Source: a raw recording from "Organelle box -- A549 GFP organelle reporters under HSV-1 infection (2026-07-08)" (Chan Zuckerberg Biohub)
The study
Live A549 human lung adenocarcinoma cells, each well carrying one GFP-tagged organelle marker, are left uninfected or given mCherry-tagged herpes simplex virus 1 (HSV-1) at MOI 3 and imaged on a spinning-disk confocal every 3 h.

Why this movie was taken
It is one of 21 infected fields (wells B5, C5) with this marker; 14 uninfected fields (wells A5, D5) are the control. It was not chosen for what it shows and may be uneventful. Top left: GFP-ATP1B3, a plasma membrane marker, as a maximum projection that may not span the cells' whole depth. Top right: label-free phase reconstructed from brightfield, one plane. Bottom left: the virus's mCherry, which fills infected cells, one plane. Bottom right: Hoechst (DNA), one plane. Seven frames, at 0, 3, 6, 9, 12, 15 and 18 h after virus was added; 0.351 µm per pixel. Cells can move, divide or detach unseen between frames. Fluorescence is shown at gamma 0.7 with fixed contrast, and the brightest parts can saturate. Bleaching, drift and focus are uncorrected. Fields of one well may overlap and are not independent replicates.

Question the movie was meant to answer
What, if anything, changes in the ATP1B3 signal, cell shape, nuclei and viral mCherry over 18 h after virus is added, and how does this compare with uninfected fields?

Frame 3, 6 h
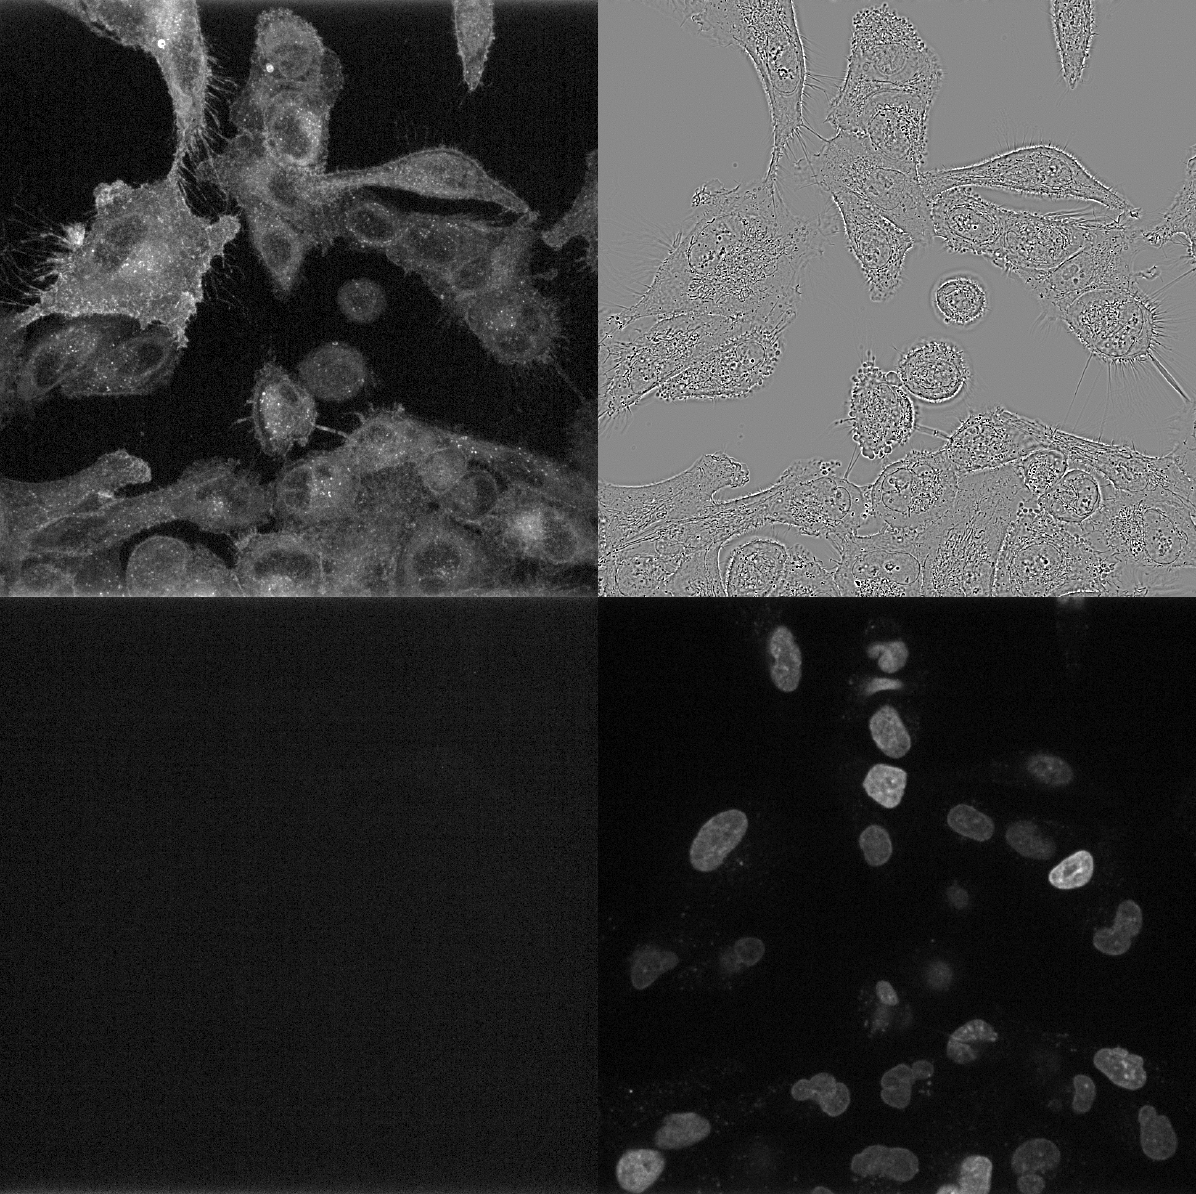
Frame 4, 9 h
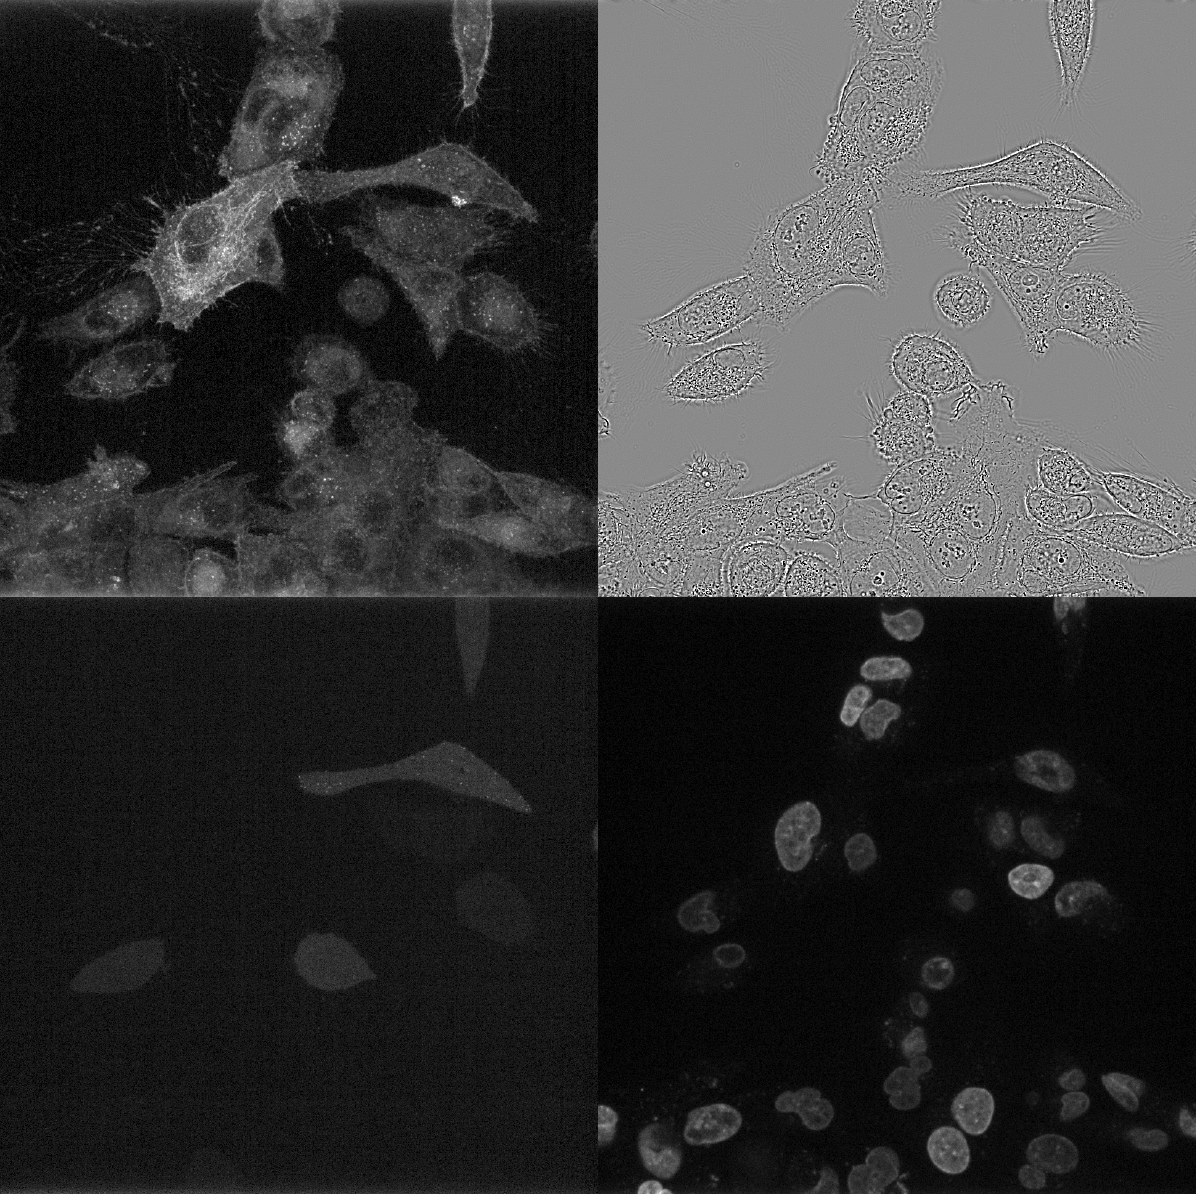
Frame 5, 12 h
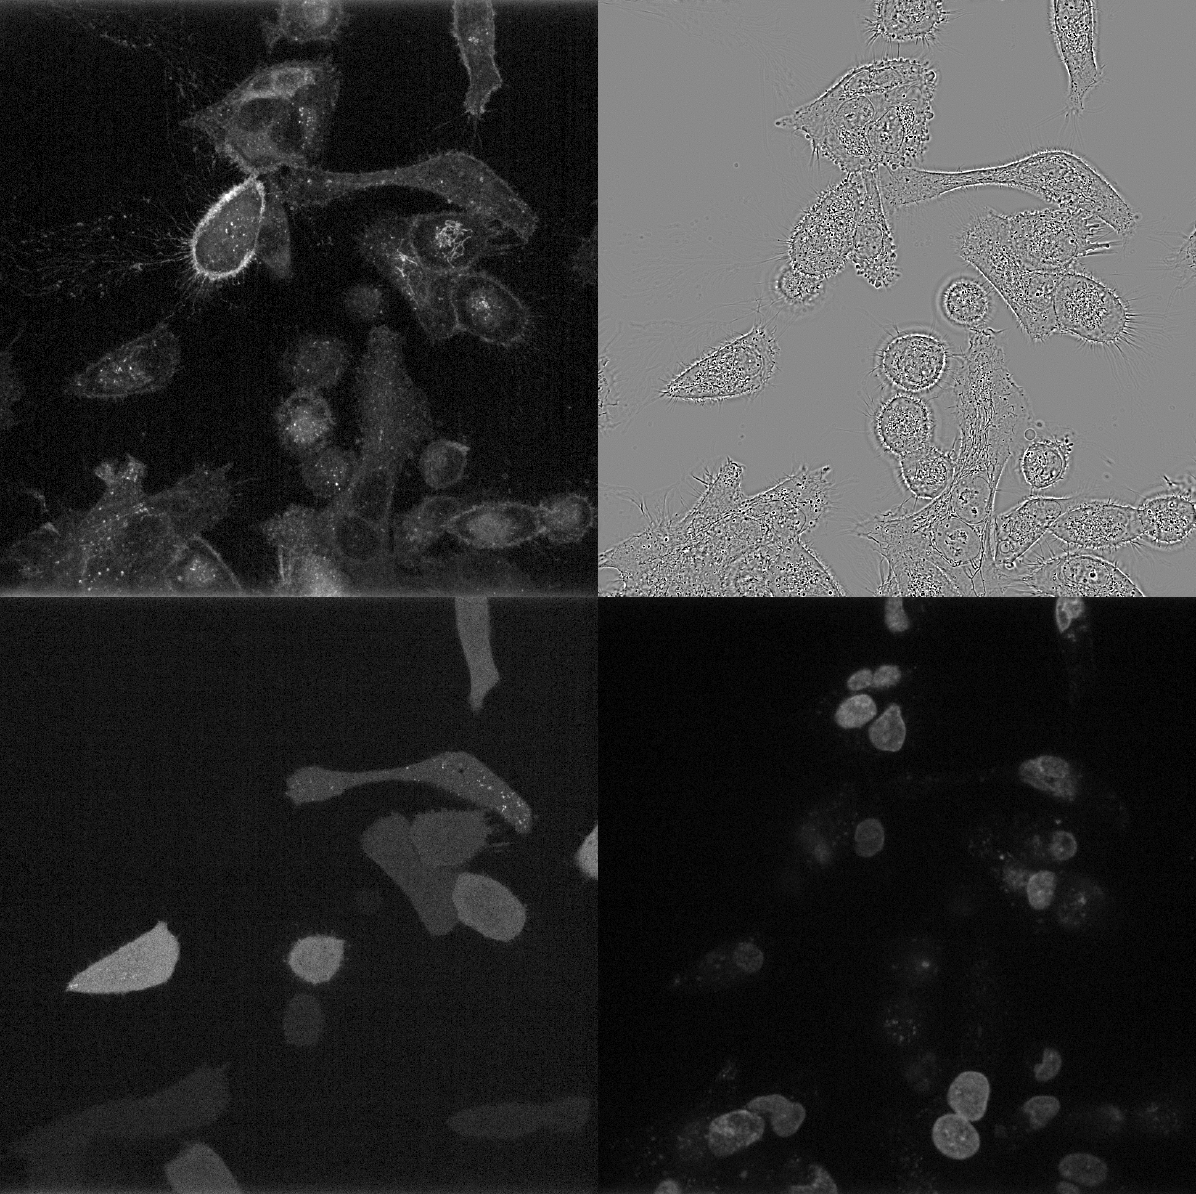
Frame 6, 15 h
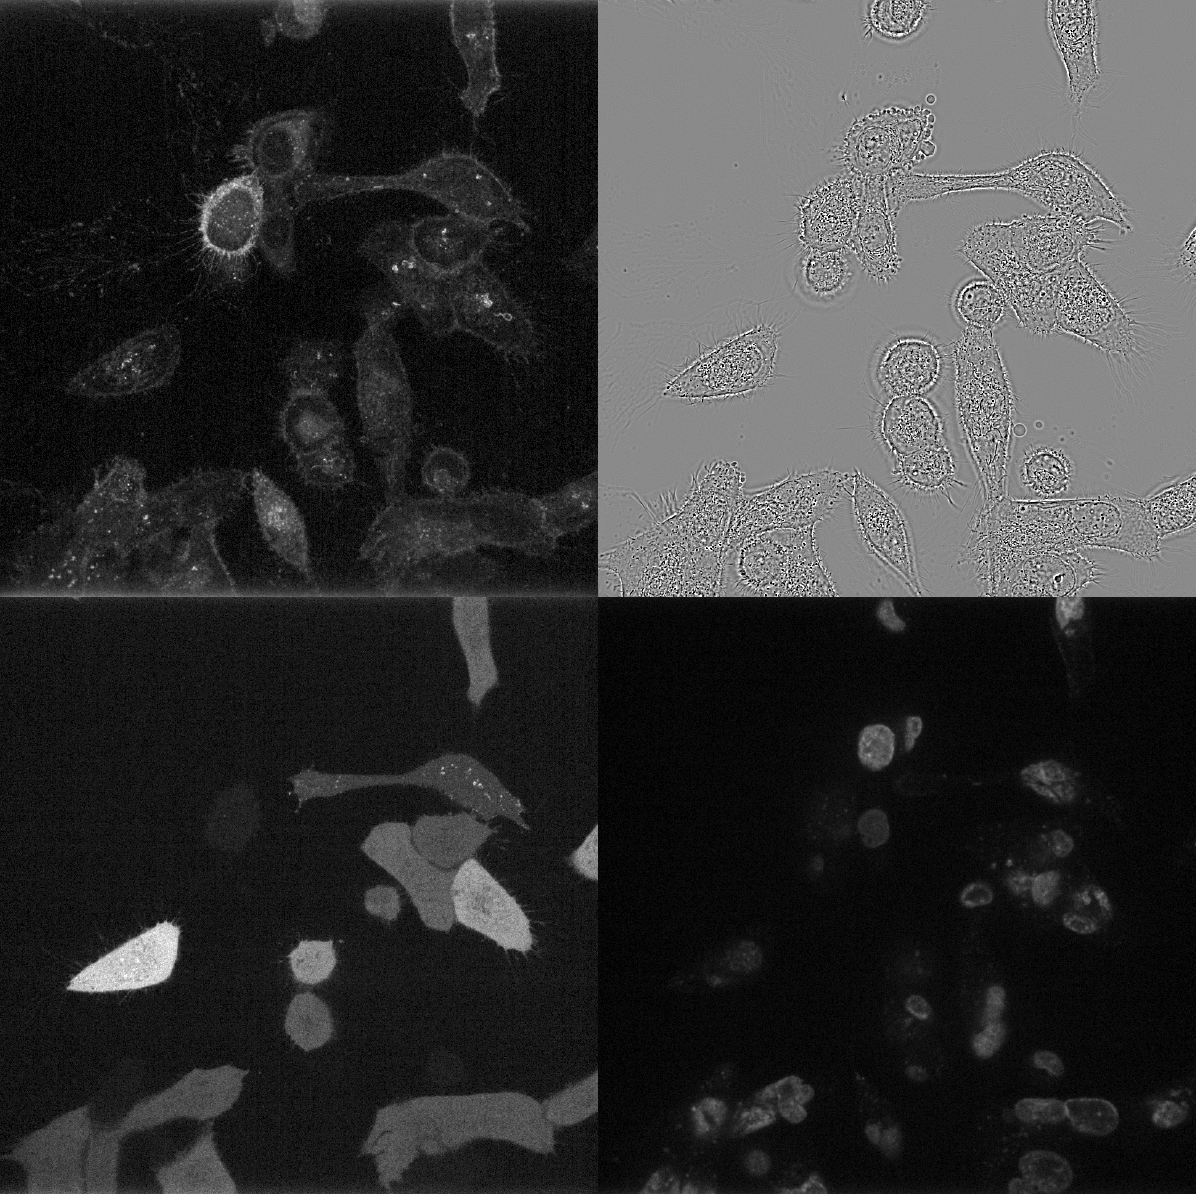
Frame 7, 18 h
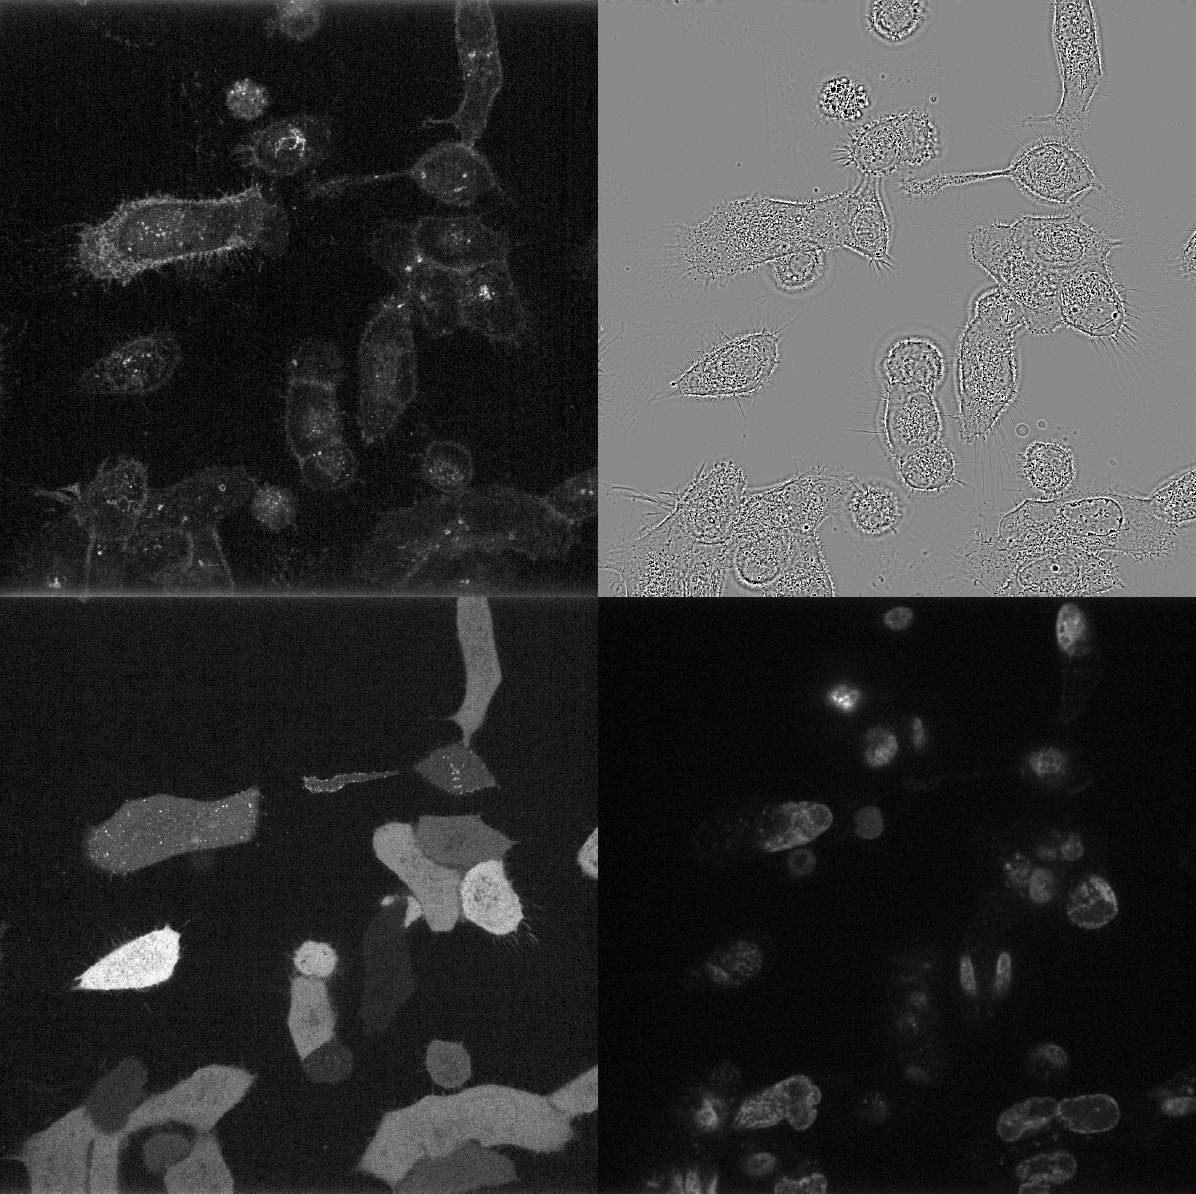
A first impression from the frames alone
ATP1B3 loss and cell retraction begin before most cells show viral reporter and spread beyond mCherry-positive cells. Seen: by 6 h ATP1B3 over cells is about half its starting level and the gaps are widening, while only two cells carry mCherry barely above background. By 18 h the signal is about a fifth of its start, with cover at 48%. Uninfected fields kept 71-95% of the signal and filled in. Established: HSV-1 suppresses host synthesis early, and a fluorescent reporter needs time to accumulate and mature. Inference: the pump marker may report an early infection state that comes before visible reporter. Alternatives are a signal from neighbouring cells, an effect of the inoculum, or unreplaced bleaching. Na+/K+ pump loss would also affect ion balance and volume, but GFP-ATP1B3 level is not pump activity.

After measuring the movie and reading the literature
Membrane pump marker fades before most virus reporter
In three fields of lung cells given herpes simplex virus, a fluorescent plasma-membrane pump protein had clearly faded by six hours, before most cells glowed with the virus's red reporter, and the cell layer then pulled back, while two uninfected fields faded modestly and filled in.

What cannot be tested comes first: the record has no inactivated virus, vhs-deficient virus, conditioned medium, synthesis assay or early viral stain, and does not name the reporter's promoter. Cause is therefore inference.

What is seen is a difference between fields. Uninfected A549 cells keep about 70% of their GFP-ATP1B3 over 18 h and fill gaps, in 2 of 2 fields. Cells given HSV-1 lose it and retract, in 3 of 3 informative fields from two wells. In the main field the signal is 0.53 of its start at 6 h and 0.19 at 18 h. Two corrections apply: controls also fade to 0.79 by 6 h, so the infection-specific loss then is about a quarter, and a GFP threshold exaggerates retraction (phase cover 0.77 to 0.58). At 3 h the difference is not significant.

Reporter comes later for most cells. At 6 h mCherry covers 1-6% of cell area; at 9 and 12 h red and non-red areas are similarly dim in all three fields. Of 10 hand-picked tracked cells, 7 dimmed to 0.20-0.52 before detectable mCherry, one of them never turning red. Three do not support the order: one faded in the same interval as its reporter appeared, one was bright until after its reporter, one was noisy. At 6 h the few red areas were brighter than non-red ones in two fields. No control cells were tracked, and the picked cells are not a random sample. So the order holds for many cells, not all. Retraction was measured by field, not by cell.

By 18 h 74-88% of cell area is red, so 'beyond mCherry-positive cells' mostly means not yet reporting rather than uninfected. The field average, divided by controls, falls with a half-life near 8.4 h. The simplest reading is reduced replacement of an existing protein. HSV is known to shut down translation in cells whose ICP4 is not yet detectable (PMC6070287) and to strip surface proteins by 6 h (PMC7539533). Rising puncta allow some active removal; unreplaced bleaching may contribute; inoculum or bystander effects remain open.

Could processing produce it? GFP is a maximum projection that may miss depth, so rounding can alter it, and field medians change as bright cells leave. But flat cells also dim and controls handled identically do not. Averaging could hide cell-to-cell differences in rate, and does for the exceptions above.

No paper found describes ATP1B3 decay in live HSV-1 infection, but it is an expected consequence of known shutoff; GFP level is not pump activity. Modest interest.

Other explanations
1. Effect of inoculum or virions, or a secreted/bystander signal, without that cell's own viral gene expression, about 13%. For: field-wide, before reporter, cell H never turns red; the equal half-lives in both wells fit this as well as infection. Against: most negative cells become positive later. Not testable here.
2. Active viral removal or degradation as main cause, about 12%. For: puncta; early surface-protein loss in PMC7539533. Against: there most surface proteins are sequestered, not lost from whole cells, while whole-projection GFP falls here.
3. Bleaching unreplaced as main cause, about 6%; as a contributor likely. For: controls fall to about 0.7 while able to make new GFP. It still needs a difference in synthesis between infected and control wells.
4. Projection, focus, cell loss or segmentation, about 4%. For: a maximum projection that may miss depth can change as cells round; Hoechst (one plane) also dims; bright cells leave the main field; the GFP threshold inflates retraction. Against: flat cells B and H dim too, phase confirms retraction, 3 of 3 infected and 0 of 2 control fields show it.

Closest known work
Nearest: PMC6070287 (opened at passages): vhs-dependent global translation shutoff in single cells with undetectable or low ICP4. Same: host shutdown precedes visible viral marker. Differs: new synthesis in fixed cells. Left as new: only that a standing membrane protein, GFP-ATP1B3, is seen fading live before most reporter signal.
PMC7539533 (opened at passages and one section): 121 annotated membrane proteins down more than 2-fold at the surface by 6 h in HaCaT, only 9 also in whole-cell lysate. Same: early surface-protein loss. Differs: population average; no ATP1B or Na+/K+ hit in text, supplementary tables not checked, so ATP1B3 may be there.
PMC6570482 (opened at passages): ICP4-negative cells had mostly met virus and are abortively infected; variable onset. Differs: no membrane protein.
PMC7948757 (opened at passages): dual-reporter HSV-1; rounding usually at the gC-mCherry stage. Differs: no pump decay.
PMC13644772 (opened at passages): pUL56 removes neuronal ion channels from the membrane (abstract); no ATP1 hit.
PMC7273502 (opened at passages): HSV-1/VZV proteome; no ATP1 hit.
PMC7925104, PMC5671993 (not opened; search abstracts): vhs RNA loss in first 8 h; onset of gene expression varies by more than 3 h.

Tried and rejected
Rejected on recount: 'same rate in every cell' (G, M1 and D do not fit); 'starts within 3 h' (3 h difference p=0.11); 'loss, then retraction, then reporter in single cells' (area not measured per cell; H stays flat; M3 was round at 0 h). Tested: retraction as only a threshold effect: partly, but phase confirms it. Control fade as whole explanation: no, ratio reaches 0.24. Negative cells staying negative: mostly not; 8-21% of area negative at 18 h. Not done: tracking control cells, and the main movie's upper column, lower cluster and bright left cells, whose identities are ambiguous across 3 h gaps. C5_2 rejected as out of focus. Hoechst dimming not used (one plane).

